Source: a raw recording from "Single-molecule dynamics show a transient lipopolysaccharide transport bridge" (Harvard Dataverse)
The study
The authors label one subunit of the machine at a time (LptA, B, C, D or E) in bacteria, inferred to be live Escherichia coli, and film single molecules by TIRF microscopy, with fast imaging for tracking and slower imaging for spot lifetimes. Other recordings include arabinose induction of LptC variants or LpxC inhibition, with controls.

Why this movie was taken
It is one of a collection made for measuring spot lifetimes in untreated cells. Grey is fluorescently labelled LptC, the inner-membrane-anchored subunit; tag and dye are unknown. Only the side of each cell next to the coverslip is lit, and cell outlines are not shown. There is one panel, no stimulus and no printed clock or scale bar. It shows the first 150 of 400 frames, 0.50 s apart (0 to 74.8 s of 200 s; exposure unknown), in a spot-rich 30.7 µm square crop at 0.080 µm per pixel. Frames are lightly smoothed and background-subtracted with fixed contrast; the brightest objects saturate. Bleaching and drift are uncorrected. Spots are diffraction-limited and can also vanish by bleaching, blinking or leaving the lit zone; some may be dye stuck to the glass.

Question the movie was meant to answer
How long does each labelled LptC spot remain visible, and does it move or stay in place meanwhile?

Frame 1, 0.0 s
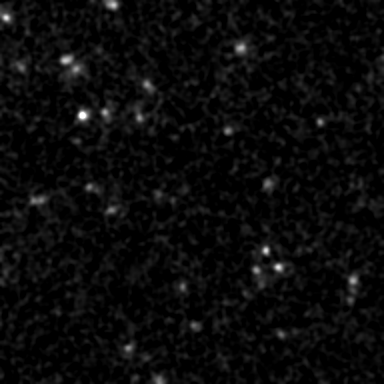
Each bacterium, probably *E. coli*, must carry LPS from the inner membrane, where it is finished, to the cell surface. From other work, LptB2FG uses ATP to pull LPS out of the inner membrane and passes it to LptC, which is held there by one transmembrane helix. LptC's periplasmic domain hands LPS to LptA, which joins the LptDE translocon in the outer membrane to complete a protein bridge. An LptC outside a bridge should diffuse in the fluid inner membrane, whereas one built into a bridge should be held nearly still by the much less mobile outer-membrane end. How long labelled LptC stays in place could therefore report how long bridges last, once bleaching is accounted for.

At the start, these untreated cells show about two dozen separate LptC spots, sparse enough to follow singly. Several lie within 1–2 µm of each other, as in one trio and one close pair, so they may share a cell, though no outlines confirm this. Compact spots suggest LptC that moved little during the exposure; elongated or hazy ones could be moving molecules, unresolved neighbours or out-of-focus label. The saturated spot may hold several dyes or be stuck to the glass. One frame cannot separate bridged from free LptC.

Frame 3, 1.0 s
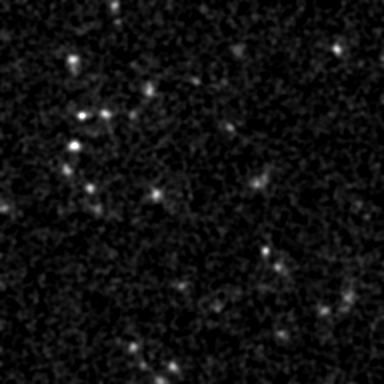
LptC already looks split into molecules that hold their place and others that roam or vanish. Several spots, including the brightest one, its close neighbour and two members of the trio, stay within about 0.1 µm for the full second. In other bacterial work, single-helix inner-membrane proteins typically wander roughly half a micrometre in 0.5 s, so these LptC molecules are probably held, perhaps by a bridge to LptDE, although dye on the glass would look the same.

Elsewhere, the corner spot and an isolated one are gone by 0.5 s, the trio's third member has faded to near background, and another spot brightens and then disappears. A spot near the right edge appears to shift by about 1 µm between 0.5 and 1.0 s, as free LptC could, though a swap between molecules is possible. New spots appear too; one beneath the brightest pair strengthens over two frames, so LptC may be entering the lit membrane and slowing there, or its dye may be recovering from a dark state. Bleaching alone cannot explain this turnover.

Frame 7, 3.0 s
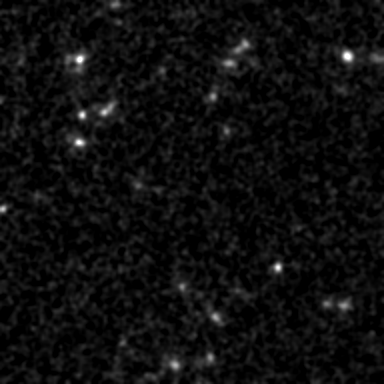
LptC now seems to pass between roaming and held states, and few molecules stay held for long. Near the upper right, one compact LptC spot becomes elongated and hazy from 1.5 s, then turns compact and bright again at 3.0 s, about 1 µm away. This probably shows an LptC diffusing and then being caught, perhaps by a bridge, although replacement by a second molecule would look similar.

The left member of the side-by-side pair at left keeps its place for the full 2 s. The bright LptC just below it dims at 1.5 s, then a bright one sits about 0.35 µm away and stays there, which fits a short hop, a blink or an exchange.

Holding also ends: a spot near the centre stays put until 2.5 s, and by 3.0 s only a faint spot remains about 1.5 µm away. That could be release into the membrane, or bleaching beside an unrelated LptC. Newcomers at top centre show that labelled LptC keeps entering view.

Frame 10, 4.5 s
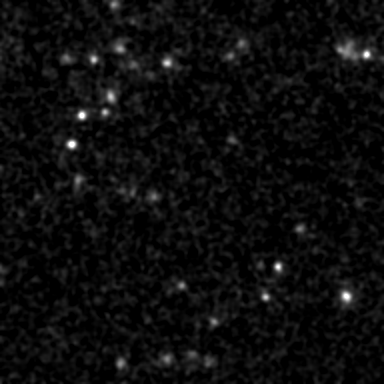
LptC now shows two behaviours side by side: a few molecules stay anchored while neighbours loosen or settle within a second. Both members of the side-by-side left pair hold within about 0.1 µm, as do one LptC at lower right and another at lower centre. The left member has been in place since the first frame, 4.5 s, consistent with a bridge, though stuck dye remains possible.

The LptC that appeared to be caught at upper right keeps its place only until 3.5 s. By 4.0 s, haze remains near there and a compact spot sits about 1.5 µm away, where a fainter LptC had been roaming, so one may have been released as the other settled. At lower right, neighbouring spots blur at 4.0 s, then one bright LptC appears, suggesting another capture.

The bright LptC below the left pair did not stay put after all: it shifts, vanishes at 4.0 s and reappears nearby, so disappearance need not mean bleaching; blinking, movement or replacement could explain it.

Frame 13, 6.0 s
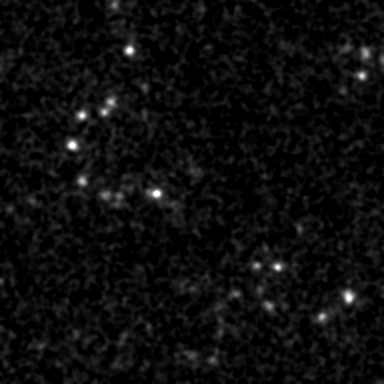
LptC keeps a small anchored set while most other molecules remain mobile or only briefly held. The left member of the side-by-side pair has now stayed in place for the full 6 s, a long hold for a free single-helix protein. Its partner and the bright LptC below also hold through this interval, as does one at lower right. Bridges could explain this; glass-stuck dye remains possible.

Near the top left, a hazy LptC signal at 5.0 s sharpens into a bright spot at 5.5 s that stays put at 6.0 s, probably another capture. At lower right, an LptC holds until 5.5 s, softens, and is replaced by a dimmer spot about 0.8 µm away, which suggests release.

At upper right, the LptC that had seemed to settle fades at 5.0 s, yet signal returns at almost the same site at 6.0 s. Blinking or a second LptC could explain that, so a gap does not necessarily mean a bridge broke.

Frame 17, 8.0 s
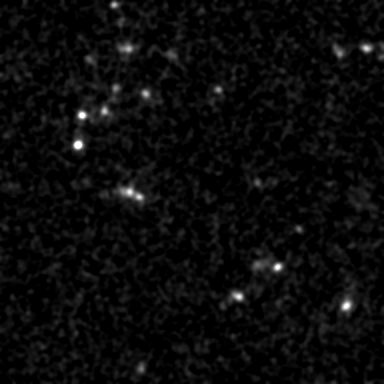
LptC keeps exchanging between held and roaming states around a few lasting anchors. The left member of the left pair has now kept its place for 8 s, and its partner persists, though dimmer; one LptC at lower right has not moved in these 2 s. Such holds fit bridges to LptDE or stuck dye. The bright LptC below the pair blurs at 6.5 s, then settles about 0.45 µm away and stays: a hop between sites or an exchange, which argues against fixed dye.

The LptC caught near the top left holds only until 6.5 s, then dims, shifts and smears. Left of centre, compact signal dissolves at 6.5 s into a streak about 4 µm long, probably several LptC roaming along one cell's membrane, and condenses again by 7.5 s. Haze at lower right likewise sharpens into a spot that stays.

The brightest lower-right signal elongates, then recentres about 0.7 µm away; one of two overlapping LptC probably vanished.

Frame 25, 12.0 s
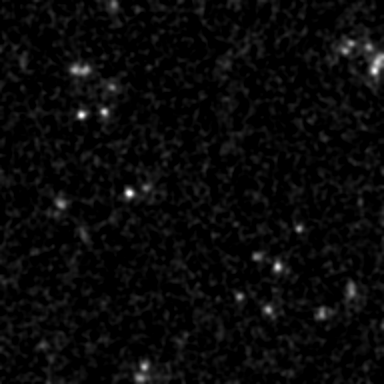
LptC keeps renewing its short-lived population while a few molecules hold on. The left member of the left pair has now stayed put for 12 s, and its partner brightens again without moving, so its earlier dimming was not loss. Two lower-right LptC, one bright and one faint, also hold for these 4 s. Bridges could hold this long, but so could dye on the glass.

The bright LptC below the pair is gone by 8.5 s and does not return to its site. Haze nearby suggests release, although bleaching cannot be excluded.

Left of centre, a compact signal disperses by 9.5 s, then sharpens at 11.5 s within about 0.1 µm of its 8.5 s position. The same site probably captured an LptC again, perhaps at a remaining LptA–LptDE end, although blinking is possible.

Above the pair, an LptC signal settles at 10.0 s and stays to 11.5 s, then becomes two dimmer spots about 0.9 µm apart. Two overlapping LptC probably separated, so this hold may not have been a single molecule's.

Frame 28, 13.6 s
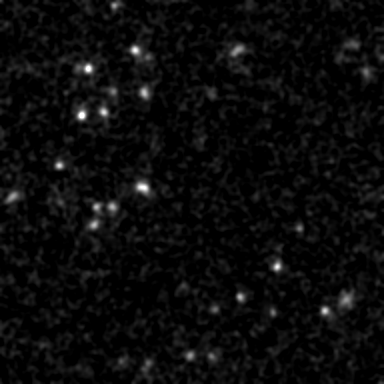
LptC keeps settling at new sites, while signal also returns to recently occupied ones. The left member of the left pair has now held for about 13.5 s. Its partner and the bright lower-right LptC remain too, and another lower-right LptC, settled since 7.5 s, keeps its place for a sixth second. Bridges or stuck dye could explain these holds.

Below the pair, a compact LptC appears at 12.6 s and stays put to 13.6 s, a likely capture. Above the pair, the two dim spots nearly vanish at 12.6 s. By 13.1 s a bright one sits within about 0.15 µm of one earlier position, so blinking or recapture there is possible.

Left of centre, the bright LptC blurs at 12.6 s, then compact signal appears about 1.2 µm away, beside its former dim neighbour's position. It could have been released and caught again, or the neighbour may simply have brightened.

The bright LptC at the right edge holds until 13.1 s, leaving only dim signal about 0.6 µm away; release and bleaching both fit.

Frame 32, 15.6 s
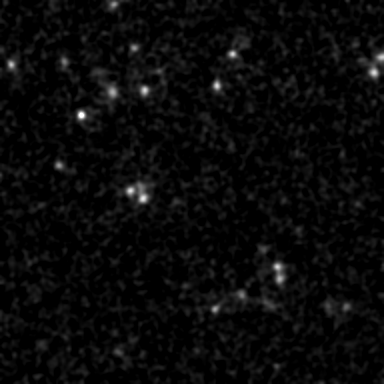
The cells lose several held LptC molecules while a few anchors persist and new holds begin. The left member of the left pair has now stayed put for 15.6 s, but its partner is lost. It keeps its usual brightness to 14.6 s, halves at 15.1 s and is gone at 15.6 s without moving. One sudden loss partway through an exposure explains that, so bleaching of one dye or release after about 15 s both fit.

The LptC below the pair has held for 3 s, supporting the suggested capture, though it is now dimmer. Farther down, a cluster of three LptC empties by 15.1 s; its right-hand member holds until 14.6 s, then disappears. Release or bleaching could account for these losses.

At upper centre, faint LptC sharpens and stays within about 0.1 µm from 14.6 s, probably another capture. The bright lower-right LptC and the one settled since 7.5 s also keep their places, and a second compact LptC appears about 1 µm from the bright one at 15.6 s, so a long-held molecule does not prevent new arrivals nearby.

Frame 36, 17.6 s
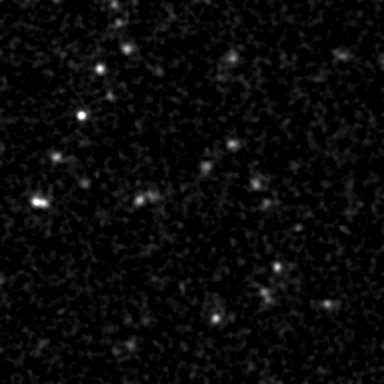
LptC now shows the whole range, from one molecule that never moves to neighbours that hold, roam and stop again. The left member of the former left pair has stayed put for 17.6 s, undimmed, so a bridge and stuck dye both remain possible. The LptC below it is no longer held: it blurs at 16.1 s, sharpens at 16.6 s about 0.35 µm away, smears at 17.1 s, then sharpens again roughly 0.9 µm away, probably one molecule released and briefly slowed twice.

Above it, LptC brightens at one site from 16.1 s and stays within about 0.2 µm, a likely capture. At far left, dim LptC becomes bright at 17.1 s and a second appears about 0.7 µm away.

At upper centre, two compact LptC give way to a streak about 3 µm long at 16.1 s, as if released along one cell. The bright lower-right LptC persists, while its newcomer vanishes, returns to the same site, then is lost; blinking or recapture fits. The lower-right LptC settled since 7.5 s is gone by 17.1 s, an intermediate hold of about 9 s.

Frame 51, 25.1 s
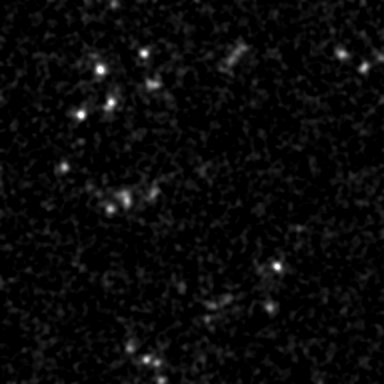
LptC keeps cycling between roaming and held states while two bright anchors outlast their neighbours. The left anchor has now kept its place for 25 s, and one lower-right LptC stays put for these 7.5 s. Both dim and recover, so a brief dip is not release. If these are single dyes, such survival shows that bleaching need not be fast enough to cause the 1–2 s losses, but two survivors are a selected sample, and stuck dye or several dyes could also last this long.

Signal also returns to old sites. Above the left anchor, the bright LptC is faint by 19.1 s and nearly absent at 21.1 s, then bright at 25.1 s within about 0.1 µm. The far-left site empties, refills by 21.1 s and empties again. Recapture at a remaining LptA–LptDE end or blinking fits. To the upper right of the left anchor, a new LptC sharpens at 23.6 s and stays within about 0.1 µm to 25.1 s, a likely capture.

Near the bottom, a streak about 3.5 µm long at 24.1 s gives way to compact spots at 25.1 s, probably roaming LptC slowing; at upper centre, compact signal becomes a streak, suggesting release.

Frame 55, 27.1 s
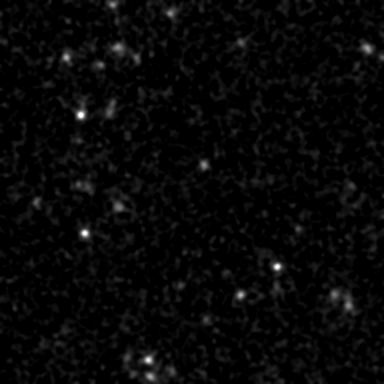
Held LptC molecules loosen in several cells while others settle, and the same two anchors outlast them. The left anchor has now stayed put for 27 s, and the bright lower-right LptC also has not moved, so a bridge and stuck dye both remain possible. The newer LptC about 2.6 µm to the upper right of the left anchor holds within about 0.25 µm until 26.6 s, about 3 s in all, then becomes a dim streak about 1 µm long, probably LptC leaving its site.

Above the left anchor, the recurring signal becomes brighter and elongated by 25.6 s, then drops sharply by 26.6 s to a faint remnant. Two overlapping LptC, lost by release or bleaching, fit better than one.

Left of centre, the compact cluster disperses into haze by 25.6 s. Below it, a faint LptC shifts about 0.5 µm, then stays from 26.1 s and brightens, a likely capture. At lower right, a streak at 26.1 s gives way to a compact spot that shifts only slightly by 27.1 s, perhaps another LptC slowing.

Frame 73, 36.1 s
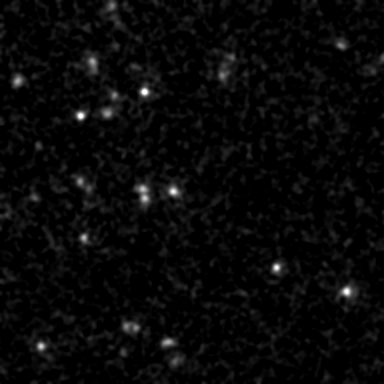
LptC is again lost from and restored to the same few sites, while two anchors outlast everything around them. The left anchor has now stayed put for 36 s, and the bright lower-right one also remains; bridges or stuck dye still fit both.

Upper right of the left anchor, a bright LptC is present at 31.6 s, absent at 33.1 s and back by 34.6 s within about 0.1 µm. The far-left site stays bright from 29.1 to 32.6 s, dips, returns at 34.1 s and fades. Both anchors stay compact at 33.1 s, so defocus is unlikely; blinking or recapture at a persistent LptA–LptDE end fits better.

At the far lower right, a compact LptC becomes a streak about 2.5 µm long at 33.1 s, then is compact again by 34.6 s and bright at 36.1 s, probably release followed by capture. The bottom group empties by 30.1 s, whereas a new lower-left LptC occupies one place from 34.1 to 36.1 s.

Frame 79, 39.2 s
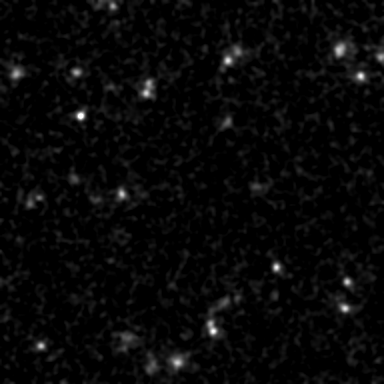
LptC keeps switching between brief stops and movement, and the apparent capture at far lower right lasts only about 1.5 s. That bright signal dims by 36.6 s and shifts about 0.8 µm. It is missing at 38.2 s while both anchors stay compact, then returns at 38.7 s within about 0.2 µm of its 37.7 s position, so blinking or recapture is possible.

Upper right of the left anchor, the compact LptC blurs at 37.1 s and then resolves into two dim spots. By 39.2 s two brighter ones lie about 0.8 µm apart, so a second molecule probably shares this recurring site and its signal cannot time one bridge.

Two likely captures begin at 38.2 s: LptC at upper centre and lower centre each stays within about 0.1 µm to 39.2 s. The latter sits beside a streak, as if other LptC roam the same cell.

The left anchor has now held for about 39 s, and the lower-right anchor also persists. The lower-left LptC has kept its place since 34.1 s, an intermediate hold.

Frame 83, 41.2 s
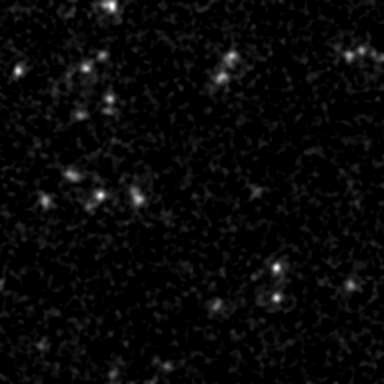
LptC settles and lets go at different sites while both anchors persist. The left anchor has now held for 41 s and the lower-right one also has not moved, though the left one dims in stages after 39.2 s, to less than half by 41.2 s, as if it held several dyes or were blinking; bridges or stuck dye still fit. About 2.4 µm below the lower-right anchor, a compact LptC appears at 39.7 s and stays within about 0.1 µm to 41.2 s, a likely capture.

Of the two captures suggested at upper and lower centre, the lower one shifts about 0.5 µm at 39.7 s and is then lost. The upper one dims at 39.7 s, but compact signal is back within about 0.1 µm at 40.2 s and then shares its cell with a second LptC about 1.5 µm away. The lower-left LptC also dims by 39.7 s, but faint signal stays at its site, so one of several dyes may have been lost.

At the recurring double site, the two positions light up in turn at 39.7 and 40.2 s, then together at 40.7 s, and both are gone at 41.2 s. Separate blinking or recapture fits better than one hopping LptC. Between there and the left anchor, haze at 40.2 s condenses into two spots about 1 µm apart, probably roaming LptC slowing.

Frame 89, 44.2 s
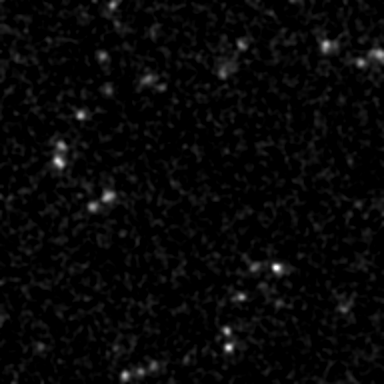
LptC keeps reshuffling around both anchors. The left anchor has held for 44 s and partly recovers from its earlier dimming, so that dip was not complete loss, though it stays at about two-thirds of its former brightness; the lower-right one is also unmoved. Bridges or stuck dye still fit both, and the left one may hold more than one dye.

In the left group, LptC signal swells to saturation by 42.2 s, dims sharply by 42.7 s and shifts as it fades, gone by 43.7 s. Several overlapping molecules that scattered or bleached fit better than one bridge. Just below the left anchor, an LptC stays put from 41.7 to 42.7 s; another, about 1.7 µm away, holds from 42.7 to 43.7 s. Both look like brief captures. The far-left LptC holds until 43.2 s, steps about 0.3 µm and is gone by 44.2 s, which suggests release before loss.

The capture below the lower-right anchor ends after about 4 s. Beside that anchor, a site lights at 42.2 s, empties at 43.2 s and refills, through blinking or recapture. Near the bottom, LptC settles at 42.7 s and remains, a likely new capture.

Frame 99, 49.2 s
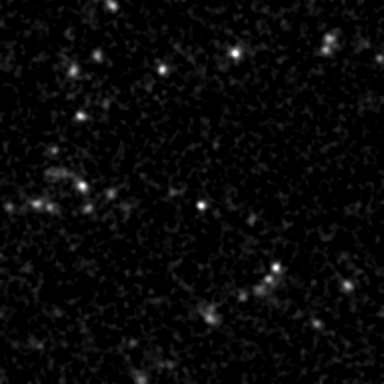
LptC settles and is lost abruptly near the right edge, without a move that can be followed. Haze there sharpens at 45.7 s into a bright spot that keeps its place until 47.7 s and is nearly gone by 48.2 s. A dimmer spot about 2.7 µm away is not where it went: that one was already visible from 47.2 s, while the first was still bright. Two LptC were present, and the first, probably caught for about 2 s, ended by release or bleaching.

The left anchor has now held for about 49 s, and the lower-right one also stays put; bridges or stuck dye still fit. About 1.1 µm from the latter, a new LptC holds from 46.2 to 49.2 s, so sites near an anchor remain usable. Right of centre, another LptC appears at full brightness at 49.2 s where nothing was visible before.

At upper left, two sites about 1.4 µm apart brighten repeatedly, but both are weak at 47.7 s while the anchors stay compact, which fits blinking or recapture. At upper centre, a streak at 48.2 s gives way to one compact spot, probably roaming LptC slowing. The bright pair below the left anchor vanishes by 45.2 s.

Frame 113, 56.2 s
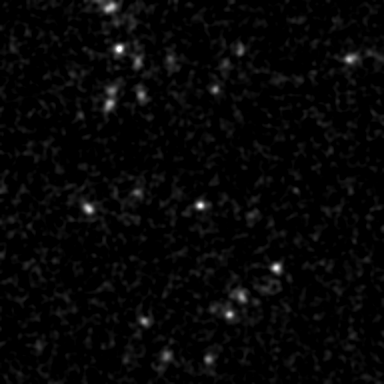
LptC loses one of its lasting anchors while another hold begins. The left anchor dims to about half by 50.2 s and its site is dark from 50.7 to 51.7 s, after about 50 s in place; only a faint signal, under a third as bright, returns there from 52.2 s. The lower-right anchor stays compact, so general defocus is unlikely. Loss in stages suits several dyes going in turn, release or partial blinking. The LptC right of centre that appeared at 49.2 s meanwhile keeps its place for the full 7 s, as a new bridge or newly stuck dye would.

In the left group, bright LptC and streaks at 50.2 s thin to faint signal by 51.7 s; LptC may have dispersed or bleached. Two bright LptC appear there at 52.2 s but are gone by 53.7 s. At 56.2 s, LptC lies within about 0.1 µm of a site occupied at 49.2 s, through recapture or blinking.

The LptC beside the lower-right anchor keeps its place to 52.2 s, fades at 52.7 s and is lost by 53.2 s, an intermediate hold of about 6 s ended by release or bleaching. At upper right, LptC changes from two spots about 1.8 µm apart at 51.7 s to one elongated signal, then to three in a row at 53.7 s, probably several molecules roaming and pausing in one cell.

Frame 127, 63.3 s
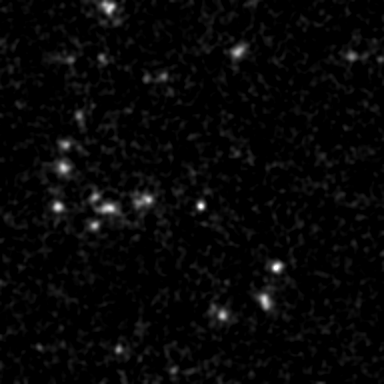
LptC appears to stop twice at one site near the right edge. The LptC there at 56.7 s is gone by 57.2 s. A compact LptC sits about 1 µm away at 58.2 s, leaving only haze at 58.7 s, and a brighter spot then sits within about 0.1 µm of the old position from 59.2 to 62.8 s before dimming. Release and recapture at a surviving LptA–LptDE end fits, as do blinking and a second, brighter arrival.

At the left anchor's old site, the dim signal rises to about half the anchor's former brightness while staying within about 0.1 µm, so weak signal can mark a long-lived site; a remaining dye, blinking or newly docked LptC could supply it. Below it, two bright LptC appear at 60.7 s, lie about 0.6 µm to the side at 62.2 s, and are back within about 0.3 µm at 63.3 s; other molecules taking their places fits better than two tethers breaking together.

At lower right, an LptC near one site is lost between 60.7 and 62.2 s. The LptC right of centre has now held for 14 s and the lower-right anchor also remains; bridges or stuck dye still fit both.

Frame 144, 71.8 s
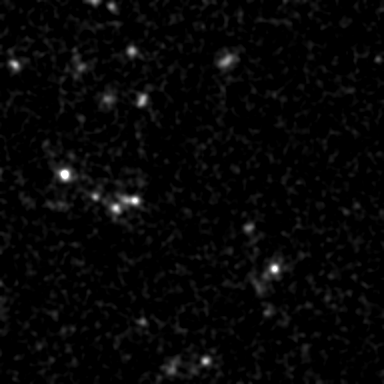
A long-held LptC right of centre is lost in one step. It stays compact, bright and in place from 49.2 to 70.8 s, about 22 s in all, but is almost gone at 71.3 s and dark at 71.8 s, with no compact spot within about 4 µm. The lower-right anchor remains sharp, so defocus is unlikely. With no clear fading beforehand, this fits bleaching of a single dye or sudden release; stuck dye would also bleach. The weak signal at the left anchor's old site, by contrast, dims again and is near background by 71.8 s.

In the left group, one LptC site is occupied at 63.3 s, empty at 64.8 s and refilled from 66.8 to 71.8 s within about 0.1 µm, strengthening the case for recapture at a surviving bridge end, or blinking.

Above it, two sites also empty and refill by 67.3 s. The lower one saturates at 70.3 s, and at 71.3 s two bright LptC lie about 1.3 µm apart; by 71.8 s only the second remains. The apparent shift is therefore loss of one of two molecules, or their merging, rather than one LptC moving.

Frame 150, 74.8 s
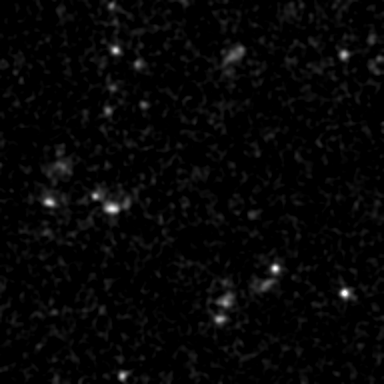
LptC still divides between tethered and roaming molecules after the loss of the one right of centre. That LptC has not returned in over 3 s, making a brief blink less likely than bleaching or release. The lower-right anchor, in place since the first frame, stays sharp throughout beside moving haze, and a dimmer LptC signal at the top edge has also been there in every frame; a bridge and stuck dye remain possible for both.

In the left group, the saturated signal elongates at 72.3 s, splits into two dim spots by 72.8 s and becomes diffuse, which suggests several LptC separating rather than one dye bleaching. About 3 µm away, the LptC settled since 66.8 s keeps its place, a hold of at least 8 s. A newcomer below the dispersing signal holds from 73.8 to 74.8 s, a likely capture.

Above this group, one LptC is compact until 72.8 s, blurs for two frames, then sharpens for one frame at 74.3 s within about 0.2 µm. Blinking alone should dim rather than spread it, so brief release and recapture near one bridge end is plausible, although a second molecule could have arrived. Visible lifetime alone therefore cannot time one bridge.

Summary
LptC hangs in the inner membrane by one helix and hands LPS to LptA; from other work, LptA and LptDE complete a bridge to the outer membrane (PMC8727689). Free LptC should roam, and bridged LptC should be held by the outer-membrane end.

In these untreated cells LptC shows both behaviours from the first seconds. Most compact spots last about 0.5–3 s, then blur, shift or vanish, while new ones settle. Some holds last about 4–9 s, and the left anchor's partner about 15 s. One LptC right of centre appears at 49.2 s, stays about 22 s and vanishes in one step by 71.3 s. The left anchor holds at full brightness to 39.2 s, dims in stages, goes dark at 50.7 s and returns only as weak signal. The lower-right anchor and a dimmer spot at the top edge outlast the movie. Clear spots become about a third fewer, so arrivals replace most but not all losses. LptC probably joins and leaves bridges repeatedly, but bridges themselves are not visible.

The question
Partly answered. LptC spots stay visible for anything from one frame to over 74 s. Of those followed for at least two frames, about nine in ten are gone within 3 s, before any correction. While compact they usually stay within about 0.1–0.2 µm, and some then appear to move 0.3–1 µm before stopping (1.0–3.0 s; 16.1–17.6 s).

The movie cannot say how often a spot's end is release, bleaching, blinking or departure from the lit zone. Frames 0.5 s apart cannot link fast molecules reliably: at 47.2–48.2 s one LptC vanishes beside another that was already there, which a sparser view would read as a jump. Some spots hold several dyes, and the longest holds are cut off. Lifetimes need bleaching correction and tracking of all spots.

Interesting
1. LptC signal returns to the same places, within about 0.1 µm, after dark gaps (56.7–59.2 s; 64.8–66.8 s). Leaving out the long-lived spots, later holds are at least twice as dense within 0.1 µm of an ended hold as 0.2–0.3 µm away, more than crowding within cells predicts. A surviving LptA–LptDE end could recapture LptC; blinking could also explain it. Fairly sure that sites recur, unsure why. Test: label LptD in a second channel, and measure blinking in fixed cells.

2. Hold times look uneven: many last seconds, one 22 s, one about 50 s and two the whole movie. The longest could be stalled or unusually stable bridges, multi-dye spots or stuck dye; the left anchor's loss in stages suggests several dyes. Low confidence in a biological cause. Test: map cell outlines, count bleaching steps, vary the frame interval, and use LptC that cannot bind LptA.

3. At upper centre, LptC forms a similarly placed and oriented streak, about 2–2.5 µm long, at 25.1, 45.2 and 74.8 s. Free LptC probably sweeps along one cell there, perhaps several molecules at once. Moderately sure. Test: image the outline and track with millisecond exposures at sparser labelling.

